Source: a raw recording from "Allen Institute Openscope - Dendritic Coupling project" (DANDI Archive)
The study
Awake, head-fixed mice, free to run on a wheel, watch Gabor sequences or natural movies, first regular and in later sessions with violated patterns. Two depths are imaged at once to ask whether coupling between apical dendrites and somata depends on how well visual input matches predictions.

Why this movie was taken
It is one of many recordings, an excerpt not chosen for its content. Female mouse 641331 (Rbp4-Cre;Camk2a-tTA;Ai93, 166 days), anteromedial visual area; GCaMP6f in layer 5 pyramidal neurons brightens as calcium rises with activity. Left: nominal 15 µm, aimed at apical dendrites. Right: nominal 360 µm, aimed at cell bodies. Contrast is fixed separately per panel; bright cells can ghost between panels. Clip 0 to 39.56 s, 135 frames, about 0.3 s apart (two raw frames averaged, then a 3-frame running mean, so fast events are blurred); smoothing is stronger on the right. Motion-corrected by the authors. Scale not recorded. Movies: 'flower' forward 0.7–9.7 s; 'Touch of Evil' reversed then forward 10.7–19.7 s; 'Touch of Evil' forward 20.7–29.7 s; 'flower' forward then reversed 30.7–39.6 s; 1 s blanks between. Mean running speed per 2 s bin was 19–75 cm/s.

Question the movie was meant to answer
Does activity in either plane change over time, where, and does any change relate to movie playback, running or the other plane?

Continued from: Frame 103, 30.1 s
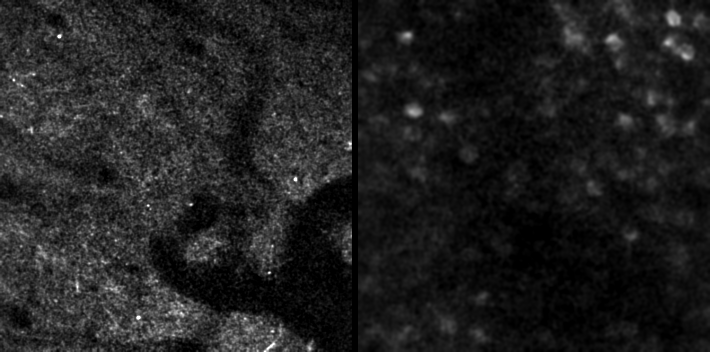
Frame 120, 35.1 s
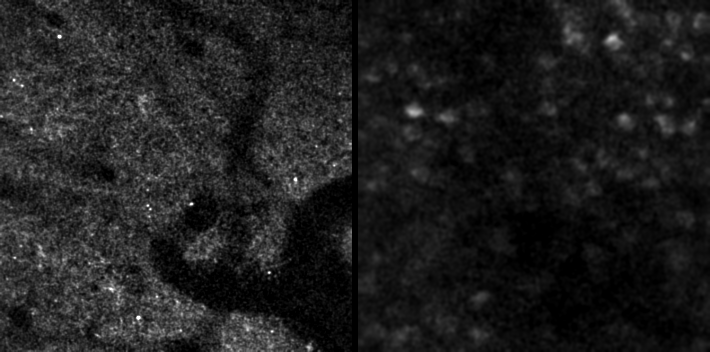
Around the second flower onset, near 30.7 s, the neuron that dominated the second clip fires strongly, and local tuft activity peaks later, before both planes settle into a quiet spell. Its soma reaches the display limit by 31.0 s and returns to its usual level by 33.4 s, this time within about 2 s. The cluster active during the blank has largely faded by about 31.3 s. A margin soma peaks at 31.6 s and a lower one at 32.2 s; both also brightened within about 2 s of the first flower onset, which hints at a response to the clip itself.

In the tufts, the recurring pair of thin processes on either side of a vessel branch brightens along its length and peaks together at 32.2–32.5 s. By 33.4 s both are nearly gone, and only a short segment reappears at 34.2 s. This is the pair's fourth joint event, which focus shifts would hardly reproduce. In mouse V1, branches of one layer 5 tuft share highly correlated calcium signals (mean r 0.92) [PMC6974354], so one neuron's tuft is a likely source.

Tuft activity has now followed all four onsets within about 2 s, but different branches are involved and similar events occur mid-clip. From 33.4 s firing is sparse, with small rises near 34.2–34.5 s in two cells that were also active about as long into the first flower clip.

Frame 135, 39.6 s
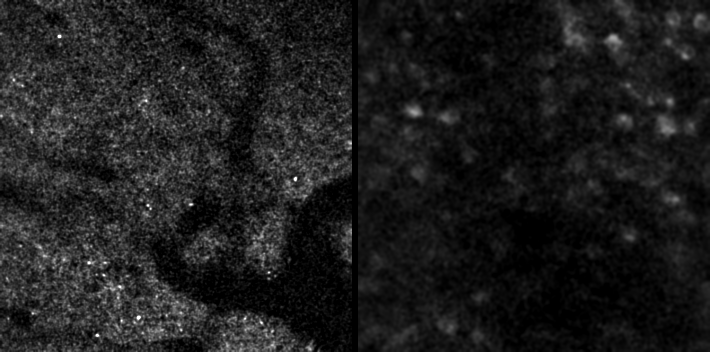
The quiet spell ends when a group of layer 5 neurons that fired together in the first flower clip fires together again, at the same time after clip onset. A small source beside the steadily visible pair and a cell near the plane's side lead at 36.0–36.3 s. By 36.6–36.9 s the dimmer member of that pair has flared, the two touching central somata have brightened and a ring-like soma has appeared; nearly all are back to baseline by 38.1 s. In the first clip the same cells rose in the same order, leading at about 5.5–6 s and following at about 6–6.5 s after onset. Such a match is best explained by the movie driving them, although later responders near 7 s in the first clip are missing here, and the time at which playback reversed is not recorded.

The compact source flares at 38.4 s, peaks at 38.7 s and fades by 39.6 s, leaving a beaded line beside it, perhaps a dendrite. The ring-like soma partly recovers, so it may be firing again.

Tufts show only puncta and short segments beside the large vessel, with no repeat of the broad response that accompanied this group the first time. So similar somatic firing occurs with and without visible tuft activation. Smaller vessel outlines blur late, so a focus shift may contribute. Running was never absent, so its role stays unresolved.

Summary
Layer 5 pyramidal neurons combine input near their cell bodies with input to apical tufts near the pia, and spikes in either compartment can influence the other. GCaMP6f reports the resulting calcium. In this running mouse, deep-layer firing was sparse and kept changing hands, but the same small groups came back. Cells clearing calcium at 0 s fired again near 10 s; a group at 6.2–7.1 s returned at 36.3–37.2 s; one active just after 10.7 s returned after 20.7 s. One neuron stayed at or near the display limit from 12.4 to about 15.6 s. Its unclipped ghost in the other panel peaked near 13.6 s and then declined.

Tuft activity was briefer and mostly local. Thin processes brightened at about 2.1, 6.5, 11.5, 21.8, 26.9, 28.0 and 32.5 s, usually fading within 1–2 s. The broadest event, at 11.5 s, spanned most of the tissue and coincided with the peak of the deep plane's average. Calcium entry along branches is likely, though slight axial movement could contribute.

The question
Activity changes over time in both planes: in individual somata (compare 0.0, 10.0, 14.2 and 21.3 s) and in thin processes superficially.

The somata relate clearly to playback. The deep pattern of 0.9–7.4 s matched the rest of the recording best 30.1 s later, when "flower" was again as far into its playback. The pattern of 15.4–18.3 s, late in the reversed-then-forward "Touch of Evil", recurred 5.9 s later in the forward showing. Both matches exceeded 99% of shuffles. In mouse V1, brief firing episodes also recur at fixed times in a repeated movie [PMC8397750]. One soma brightened in all four blanks, ever more weakly, suggesting an offset response. Tufts brightened within about 2 s of all onsets, but no comparable repeat of branch patterns was found.

The planes' average signals rise and fall together (r about 0.95, no lag beyond one frame). Dark vessels share about half the fluctuation and crosstalk exists, so part is common background light. Local branch activity followed the number of active somata only weakly (r about 0.27, mostly from 10.6–13 s). No branch was traced to its soma. Running's effect is unresolved: rest was never sampled, and neither plane's average rose with speed across the 2 s bins.

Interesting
1. The margin soma fires within a second of both "Touch of Evil" onsets (11.2 and 21.3 s), with several partners, and again at 14–16 s. It may respond to particular images. I am confident of the recurrence, less of the content. Aligning many repeats by movie frame and playback direction would test this.

2. One neuron stayed bright for over 3 s at 12.4–15.6 s, yet for only about 2 s at 31.0–32.2 s. The difference points to prolonged drive rather than slow clearance in that cell. I am fairly sure of the durations; unclipped traces and spike inference would help.

3. Two thin processes, nearly half the plane's width apart, lit up together at 21.8, 26.9, 28.6–30 and 32.5 s (r about 0.95). That argues against independent local spikes. Branches of one V1 layer 5 tuft are similarly correlated [PMC6974354], so they may belong to one neuron. My confidence is moderate, since shared input is possible; sparse labelling, imaging connected branches and somata together, would settle it.

